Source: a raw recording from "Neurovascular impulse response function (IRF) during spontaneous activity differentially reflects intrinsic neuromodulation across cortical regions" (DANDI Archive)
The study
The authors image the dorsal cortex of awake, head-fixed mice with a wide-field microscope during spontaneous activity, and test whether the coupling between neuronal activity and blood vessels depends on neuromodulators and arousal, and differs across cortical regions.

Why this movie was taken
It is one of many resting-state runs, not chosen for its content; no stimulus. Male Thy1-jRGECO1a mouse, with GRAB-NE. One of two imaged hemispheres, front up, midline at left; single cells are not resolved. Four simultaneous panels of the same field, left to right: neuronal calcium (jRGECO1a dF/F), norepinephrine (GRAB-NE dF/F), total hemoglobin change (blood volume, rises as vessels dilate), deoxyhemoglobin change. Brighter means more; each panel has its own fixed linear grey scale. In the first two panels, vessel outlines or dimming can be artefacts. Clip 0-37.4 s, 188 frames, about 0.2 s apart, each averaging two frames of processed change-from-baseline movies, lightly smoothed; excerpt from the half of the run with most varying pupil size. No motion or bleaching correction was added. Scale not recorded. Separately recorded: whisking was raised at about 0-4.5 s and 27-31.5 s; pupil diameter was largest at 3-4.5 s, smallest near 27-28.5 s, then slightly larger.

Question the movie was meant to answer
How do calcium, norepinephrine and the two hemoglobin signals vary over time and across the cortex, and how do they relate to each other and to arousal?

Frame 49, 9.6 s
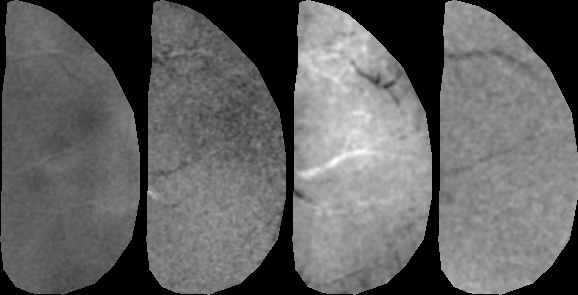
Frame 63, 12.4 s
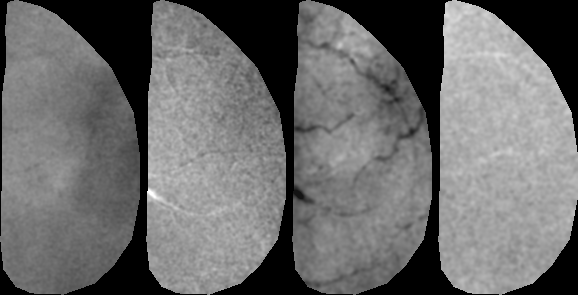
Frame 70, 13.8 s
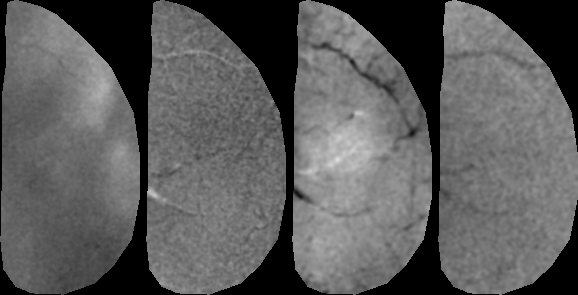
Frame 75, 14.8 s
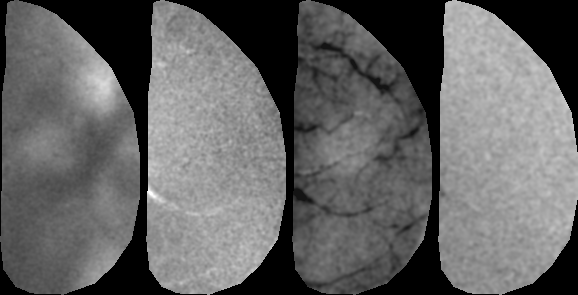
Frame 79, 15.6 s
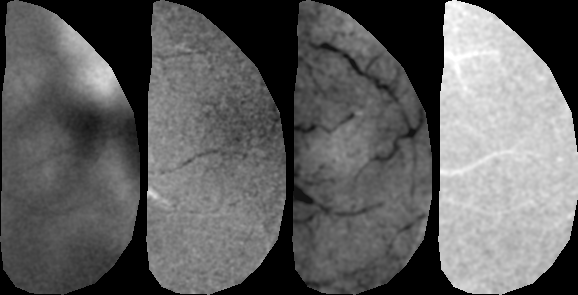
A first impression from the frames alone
Local norepinephrine-sensor dips sit over locally silent neurons, while local calcium bursts leave little matching norepinephrine rise. Frames show: when a calcium patch becomes very dark, the GRAB-NE panel often darkens at about the same place: anterolateral at 9.6, 11.6, 15.6 and 18.0 s, lateral at 22.4-22.6 s, central-anterior at 24.4 s. Bright calcium patches, such as lateral at 34.0 s or anterolateral at 15.6 s, have no equally obvious bright counterpart. The match is imperfect: the frontal silence at 21.2 s has little counterpart. Inference: simple linear crosstalk should work in both directions, so the asymmetry is unusual. Either norepinephrine tone varies locally and its loss permits local silent states, or a non-linear correction, a shared optical factor or the display range creates the asymmetry. Locus coeruleus release is usually regarded as diffuse, so real local dips would matter.

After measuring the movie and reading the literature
Norepinephrine dips partly look like calcium-signal bleed-through
Dark norepinephrine patches do sit over silent cortex, but calcium bursts brighten that picture almost as much and just as quickly, which points mainly to light from the red calcium sensor leaking into the green channel, although untested controls and leftover darkening keep this unproven.

The controls that would settle the cause (a mutant green sensor, a mouse without jRGECO1a, raw frames) were not available, so what follows separates pattern from cause.

Pattern. The first reader saw the norepinephrine (GRAB-NE) picture darken over silent cortex. That is real: 49 of 51 local calcium-dip times carry an NE dip, and local correlation (0.41-0.49) far exceeds shift and cross-movie nulls. The reader also thought bursts leave little rise. As a rule this fails: 78 of 79 calcium-peak times carry an NE rise, and the 34.0 s lateral burst gives the largest change tabulated, +0.85%. Slopes for rises and falls do not differ significantly in 6 of 6 movies after hemoglobin adjustment, though an injected dip-only effect is found every time.

The impression still had a basis. In twelve selected frames, dark patches have more NE change per unit calcium than bright ones (0.184 vs 0.076). Removing slow drift narrows this to 0.146 vs 0.098, and the lateral half of the main movie is borderline. A mild dip excess in this movie is therefore not excluded; it does not repeat consistently in the same mouse.

Cause, inferred. The fast coupling is a spike within one 0.2-s frame, with gain roughly flat to 2.4 Hz, a stable coefficient in three runs of one mouse (0.087-0.092), and little change under hemoglobin regression. This fits light from jRGECO1a leaking into the 470-nm frames. A system of matching design measured that leak at 3-9% and left it uncorrected (PMC11177117). That this dataset shares those optics is inferred from the record; the source paper could not be found.

Against it: subtraction removes only 30% of local NE variance in this movie and 0-2% in the three other mice. Much of the named dips remains, for instance -0.43 of -0.56% at 9.6 s and -0.35 of -0.71% at 22.4 s, and the strong 15.6 s burst shows no rise. Low-frequency gain exceeds high-frequency gain in four of six movies, and PMC11177117 found 5-10% too much for its own data. Slow drift, hemoglobin error, flavoprotein fluorescence or real local norepinephrine must supply the rest; the movies cannot separate them. Cellular-scale NE heterogeneity is already reported (PMC11134306).

I put crosstalk at about 70% for the fast match in mouse 186, and find no support for norepinephrine loss permitting silence. The practical lesson is to remove a calcium-proportional term before reading local structure in this channel.

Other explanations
1. Endogenous green (flavoprotein) fluorescence: an activity-linked green rise is known (PMC5759369). Fits a lagged tail (summed kernel 0.2-0.8 s about 0.03-0.07 in mouse 186), less well a lag-0 spike. About 12% as main cause. Untested.
2. Real local NE change: could supply the tail, the slow gradient and the mild dip excess in the main movie. Against it for the fast part: sensor kinetics and diffusion should low-pass (established knowledge), gain is roughly flat, and no NE lead of the same sign was found (lead sums for dips are slightly negative, -0.032). About 8% as main cause. Untested.
3. Hemoglobin correction error or shared reflectance noise: local NE-HbT r -0.13 to -0.69; a likely part of the slow patches. The fast slope survives in-band Hb regression. About 10% for the fast match, higher for slow darkening.
4. Slow drift plus display range making dips look stronger: seen in part, as detrending narrows dark/bright NE-to-Ca ratios from 0.184/0.076 to 0.146/0.098, and clipping reaches 13.5% at 36.6 s. It does not remove the whole gap.

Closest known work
Nearest: PMC11177117 (opened), widefield jRGECO1a plus GRAB-ACh3.0. Same: 470/565-nm excitation, one camera, multiband emission filter; reports off-peak jRGECO1a excitation at 470 nm, 3-9% crosstalk varying in time and space, not corrected; recommends a mutant or EGFP control. Differs: GRAB-ACh; no rise/fall slopes or local dips; judged the effect minimal. Left as new here: only an indirect estimate of a similar coefficient in GRAB-NE movies, not a biological finding.
PMC11134306 (opened in passages): two-photon prefrontal GRAB-NE2h and Ca; local NE decouples from global. Same theme; 15-um scale, not large widefield patches.
PMC10238096 (opened in passages): LC axons broadly synchronised with some heterogeneity; coherence falls off above about 1 Hz.
PMC5759369 (opened in passages): flavoprotein green signal, rival for the tail.

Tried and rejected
- One-sided (dip-only) coupling: rejected as the main pattern; the test finds an injected dip-only effect 10/10 in every movie. A mild dip excess is not rejected.
- NE dips leading silence: no clear same-sign lead in the main movie.
- Hb or shared reflectance noise as the fast cause: in-band regression leaves the slope.
- Chance overlap: shift and cross-movie nulls.
- Duplicate frames: none; clipping matters near 36.6 s.
- Processing of the excerpt: two frames are averaged to 0.2 s, so lags under about 0.1 s are blurred and 'zero lag' means within one frame; 1-px smoothing is purely spatial and each grey scale is linear. These could not by themselves make one panel copy another, but clipping can flatten extremes. Subtracting the frame mean forces local rises and falls to balance in space, so absolute dips are not measured. The authors' own hemoglobin correction, applied upstream, could contribute and could not be undone.
- Slow NE gradient: one mode holds 74% of slow residual variance; cause unresolved.

